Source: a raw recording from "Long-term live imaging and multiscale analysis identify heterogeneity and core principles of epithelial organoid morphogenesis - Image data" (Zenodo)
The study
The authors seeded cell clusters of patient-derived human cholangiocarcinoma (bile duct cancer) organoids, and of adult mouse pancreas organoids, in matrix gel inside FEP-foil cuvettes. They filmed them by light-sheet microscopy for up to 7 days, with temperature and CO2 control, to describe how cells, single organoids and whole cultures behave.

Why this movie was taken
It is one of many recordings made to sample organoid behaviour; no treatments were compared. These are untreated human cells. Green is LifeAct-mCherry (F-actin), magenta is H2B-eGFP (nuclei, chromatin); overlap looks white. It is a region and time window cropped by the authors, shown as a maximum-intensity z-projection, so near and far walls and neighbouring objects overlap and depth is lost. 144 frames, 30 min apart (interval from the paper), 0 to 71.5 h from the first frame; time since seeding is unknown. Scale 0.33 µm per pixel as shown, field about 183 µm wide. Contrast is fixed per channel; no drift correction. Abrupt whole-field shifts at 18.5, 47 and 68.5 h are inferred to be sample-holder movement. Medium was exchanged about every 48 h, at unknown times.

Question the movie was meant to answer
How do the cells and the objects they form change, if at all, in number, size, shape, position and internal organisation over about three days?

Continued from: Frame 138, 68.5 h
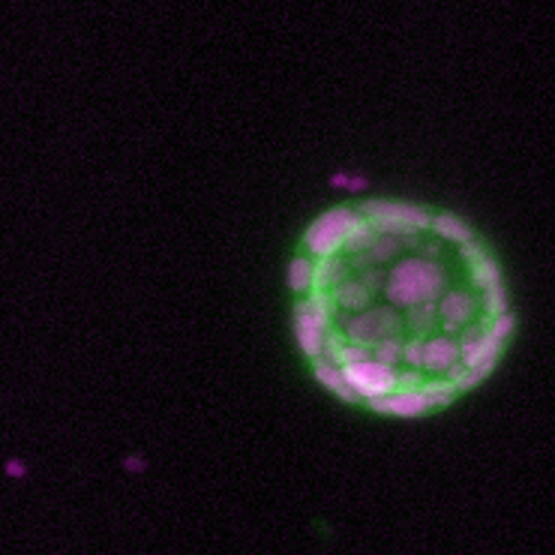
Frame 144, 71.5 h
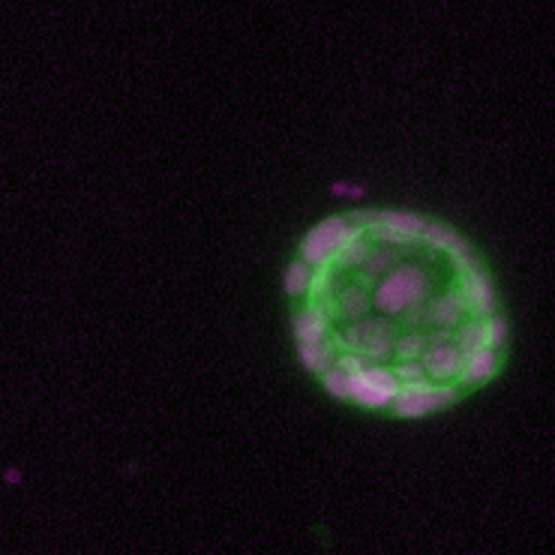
The organoid stops inflating and keeps its hollow form. Its nuclei and F-actin contours draw together by only about 3 to 4% over 3 h, so slight drainage or contraction is likely, with no rupture or collapse. Fluid secretion into the lumen is probably balanced, or slightly exceeded, by leakage and wall tension. The outline seems to lose more, from about 73 µm to roughly 74 × 69 µm, but much of that appears at 70.5 h, when the whole view dims and blurs, so the outline overstates the change.

The wall becomes more angular: the inner F-actin border straightens, the corner on the right rim smooths by about 70.5 h, and another forms lower down by 71.5 h beside a flattened stretch. Local actomyosin tension or a bulging cell could cause this.

A hooked F-actin strand separates again inside the lower-left border, so the partition had probably not been fully absorbed at 68.5 h, and a fold or septum may persist.

The broad nucleus narrows to an oblique oval and shifts about 4 µm, probably through tilting, while the brightest nucleus holds its place, so rotation remains minimal. No division is identifiable. H2B dims abruptly at 70.5 h in debris as well, so that is not a chromatin change.

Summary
Bile duct cancer cells turned a solid cluster into a hollow, F-actin-bordered organoid, probably by combining cohesion, division and fluid secretion into a lumen. The lobed cluster compacted into a near-sphere about 38 µm across by 9 h, then widened to 48 µm by 18 h as its interior dimmed and nuclei took up the rim. From about 20 h its wall rotated collectively, crossing its own face at 5–7 µm/h, but not steadily: in this view rim nuclei turned counterclockwise to about 31 h, clockwise from 32 to 37 h, counterclockwise again from 38 to 46 h, and after a pause weakly clockwise until about 56 h. Size was not monotonic either. Width reached about 55 µm at 36 h, fell to about 48 µm at 41–42 h, recovered by 46.5 h, and then rose mainly from 56 to 64 h, reaching about 73 µm as the compartments seemed to merge, before levelling off. Inner F-actin contours, probably apical borders, enclosed a dim space from 41 h and a second by 46.5 h. Separating chromatin at 22.5–23 h, 33.5, 44.5 and 48.5 h shows divisions, those at 23, 44.5 and 48.5 h with traceable daughters; a pair at 32.5 h and plates at 65 and 67 h are probable ones. One cell detached around 18 h and probably died. The neighbouring cluster, with many compact chromatin bodies, never grew.

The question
The movie answers this partly. Size, shape and organisation are clear: a lobed cluster at 0 h, a smooth hollow sphere at 18.5 h, an organoid with inner contours at 44 and 56 h, and one large cavity under a single layer of rim nuclei at 71.5 h. Diameter nearly doubles after compaction, roughly six- to sevenfold in volume if spherical. Cell number rises, because divisions are seen and at least eight nuclei at 9 h become roughly thirty resolvable ones by 64–68 h, but projection prevents an exact count. Object number does not change by merging or splitting; the second cluster merely leaves view after about 56 h. Position is least certain: holder movement and drift dominate, although rotation and small displacements relative to debris are credible.

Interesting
1. The rotation changes sense every 6 to 12 h, with all sectors of the rim turning together and debris holding its arrangement. Human mammary alveoli, by contrast, were reported to rotate persistently without changing direction (PMC10903482). The sheet may truly reverse, or its axis may tip through the image plane. Rotation was also strongest while size was flat or falling and least during the 56–68 h inflation, so wall stretch might weaken traction. Confidence is high that the visible sense changed, low on the cause. Tracking nuclei in 3D would separate reversal from tilt; perturbing integrins or chloride secretion would test the link to filling. CFTR inhibition alone may not suffice, since gallbladder organoids without apical CFTR still swelled (PMC9171199).

2. The organoid lost perhaps a quarter to a third of its apparent volume between 36 and 42 h and regained it by 46.5 h. Another organoid from the same recording session shrank and refilled twice at other times, and was growing during this dip, so leakage from the individual lumen fits better than a shared medium change or imaging fault. Turning of a non-spherical body could contribute. Confidence is moderate. True volumes from the unprojected stacks and a luminal dye would decide, and would also show whether the two F-actin-bounded compartments really became one by 68 h, given the hooked strand still present at 71.5 h.

3. The brightest nucleus was followed through much of the movie without a recognised division, while other wall cells divided, including another bright nucleus that rounded up at the lower pole at 48 h. It could be polyploid or cell-cycle arrested, a strong H2B expresser, or two overlapping nuclei; its identity across gaps is not certain. Confidence is low. FUCCI reporters and integrated DNA measurements in 3D would distinguish these.

